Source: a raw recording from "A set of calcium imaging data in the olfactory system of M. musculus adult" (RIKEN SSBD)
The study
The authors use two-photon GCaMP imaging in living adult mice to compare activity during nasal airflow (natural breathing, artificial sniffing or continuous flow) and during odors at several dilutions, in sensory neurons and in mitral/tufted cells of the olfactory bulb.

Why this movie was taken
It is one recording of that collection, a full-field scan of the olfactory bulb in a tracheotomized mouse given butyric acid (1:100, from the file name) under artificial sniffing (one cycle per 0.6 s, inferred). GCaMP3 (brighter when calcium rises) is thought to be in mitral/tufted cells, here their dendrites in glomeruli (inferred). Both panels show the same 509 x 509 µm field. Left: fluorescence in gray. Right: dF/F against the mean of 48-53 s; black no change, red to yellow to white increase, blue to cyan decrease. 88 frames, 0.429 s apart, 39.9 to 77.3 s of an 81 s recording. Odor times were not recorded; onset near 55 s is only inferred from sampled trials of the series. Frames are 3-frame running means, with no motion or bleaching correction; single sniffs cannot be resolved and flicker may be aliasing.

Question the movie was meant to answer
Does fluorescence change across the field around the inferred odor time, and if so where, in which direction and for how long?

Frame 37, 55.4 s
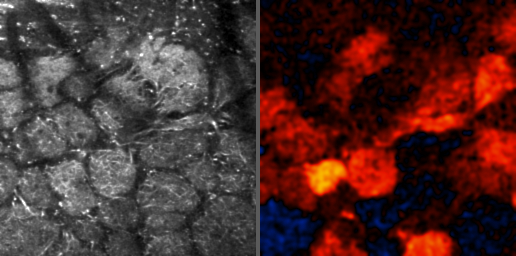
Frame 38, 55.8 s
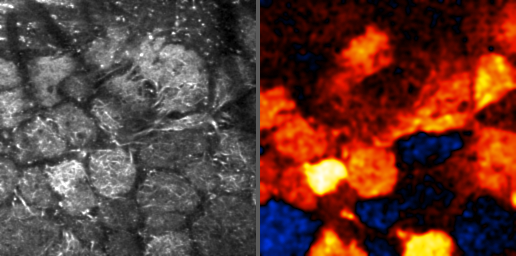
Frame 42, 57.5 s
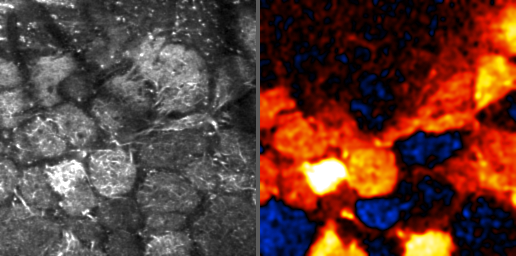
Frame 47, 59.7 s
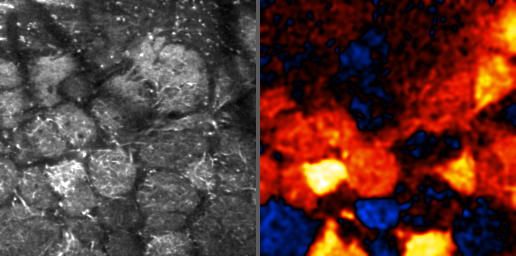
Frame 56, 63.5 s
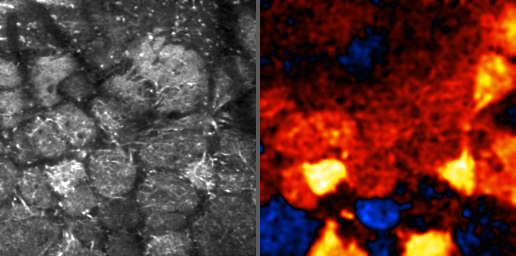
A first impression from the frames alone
One glomerulus fires only at the edges of the stimulus: brief onset burst, dip during odor, then an off-phase longer than the burst. Seen: calcium rises at 55.4 s, is near reference by 57.5 s, sits patchily below reference from about 58 to 68 s while neighbors stay active, switches on at 68.7 s and is still raised at 77.3 s. The notes report the same course in trials 4 and 6. Known: suppressed mitral/tufted calcium in mouse bulb nearly always came with reduced glutamate input (PMC8059884). Inference: the tufts may be inhibited during odor and released at the end, or their sensory axons may themselves have an on-off course. The off-phase is far longer than GCaMP3 decay, so it needs lasting excitation or disinhibition.

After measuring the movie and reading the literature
One glomerulus responds at odor start and end
In a mouse given butyric acid, one small relay station of the olfactory bulb brightens for about 1.4 seconds when the odor seems to arrive, goes quiet for about ten seconds while its neighbors stay active, and brightens again for at least nine seconds after the odor seems to stop, in all three repeats examined; the cause was not tested.

The cause cannot be tested with these files: there are no valve times, concentration trace, blanks, dilutions, other odor durations or axon movies. The time course itself holds. One glomerulus beside the large bright one shows, in 3 of 3 trials, a burst of about +80% lasting 1.4 s at half height, silence with a dip while neighbors stay active for about 12 s, and a second response of +41-54% that is still +27-38% at 75-77.4 s.

Could the processing have made it? Registration does not change it, saturation is negligible, nearby glomeruli return to baseline, and the on and off maps coincide (correlation 0.96-0.98). The three-frame running mean spreads a step over two or three frames, about 1 s. It can broaden the burst but cannot create a 10 s gap, a 9 s off-phase, or a relative delay between regions averaged alike. The excerpt ends at 77.3 s, so the off duration is only a lower limit. The detector offset was not subtracted, so percentages may be too small; signs and timing are unaffected.

How special is it? By a preset rule, 1 of 28 regions shows the full course in trials 5 and 6, and 2 of 28 in trial 4. The second rise alone is not private: 4 of 28 other regions have one in all three trials. One region is purely off in all trials.

Two results cut against my first reading. Uncorrected, the dip returns near rest by 65-67 s, which argued against rebound from inhibition. With nearby light subtracted it lasts, at -7 to -11%. The first reader's sustained dip may thus be right; full subtraction may also overcorrect. And the second maxima in other regions are scattered over 69.1-73.9 s, so a single clearing odor does not explain them neatly.

I still lean slightly to a sensitive glomerulus that is quiet at plateau concentration and answers rising and residual odor (about 40%): its second rise lags the early fall of other regions by about 1.2 s and the pure off region by 0.7-1.3 s, and high-concentration adaptation of sensitive glomeruli is published. Release from inhibition or a network after-response is almost as likely (about 38%) and is the suggestion of the nearest paper opened, PMC13066794. What remains new is only the joining of burst, silence and longer off-phase in one glomerulus, among passages read; the source paper was not readable and may plot it.

Decisive: the same field at lower dilution and varied duration with a gas detector, blank valve trials, and axon or glutamate imaging. The concentration account predicts that at low dilution the glomerulus stays on through the odor and loses its separate second rise.

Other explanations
1. Release from circuit inhibition, or a network or feedback after-response (about 38%, not separable from the leading account). For: after surround subtraction suppression lasts to odor end (-7 to -11%); 1 of 28 regions is purely off in all trials; PMC13066794 reports rebound after suppression and long persistence and suggests released inhibition. Against: the target rises 0.7-1.3 s later than the pure off region; without subtraction the dip has mostly faded by then.
2. On-off course or inhibition already present in the sensory axons, without residual odor (about 13%). For: suppressed mitral/tufted calcium nearly always came with reduced glutamate (PMC8059884). No axon movie.
3. Valve, pressure or airflow change at both edges (about 6%). For: the study concerns airflow. Against: a 9 s off-phase fits a brief switch poorly. No blank trial.
4. Separate overlying structures for on and off parts (below 2%): map correlation 0.96-0.98.
5. Motion, bleaching, saturation, display or averaging (below 1%): a check, and three repeats. Running mean and excerpting are treated in the full report.

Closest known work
Nearest: PMC13066794 (opened), mitral/tufted glomerular calcium in mice (and locust neurons). Same: activation after odor end of glomeruli suppressed during odor, lasting seconds to a minute; inhibition release suggested. Differs: ON and OFF ensembles described as nearly mutually exclusive and anticorrelated; 5 s odors timed with a detector. What is left as new: the onset burst, silence and longer off-phase joined in one glomerulus, not described in the passages read.
PMC8059884 (opened): glutamate onto mitral/tufted dendrites; onset-only transients, biphasic responses in 26/748 pairs (3.5%), more adaptation at high concentration; 2-4 s odors, no long off-phase in passages read.
PMC3578271 (opened): off-responses in 2% of 91 responding glomerular regions; off latency in off cells followed odor duration; rebound firing in 4 of 7 inhibited cells; synthetic dyes, typically 2 s pulses.
PMC11908152 (opened): non-monotonic concentration responses; no post-odor course in passages read.
PMC4219419 (opened): 15 s odors; tufted cells phasic, no off-responses in almost 1000 pairs; mitral cells occasionally off. Cell bodies.
PMC7198493 (opened): silencing of sensory neurons by sustained depolarization, mainly in cells lacking olfactory marker protein; a mechanism lead only.
PMC6175855, PMC4585128 (opened): nothing relevant in passages found.

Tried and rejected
Motion, bleaching, saturation and mixing of two structures. The dark-vessel trace as a control: dim, itself responding, percentages inflated. Strict uniqueness: a second region passes in trial 4, and 4 of 28 others share a second rise in all trials. My earlier list of four second-rise regions changed: the top-right one misses the preset threshold in trial 5; a far-left one passes in all trials. My earlier claim that the dip clearly fades is withdrawn: it does so only without surround subtraction. Search 30 was refused (no searches left). Sniff-linked ripple not interpreted, because it is aliased.

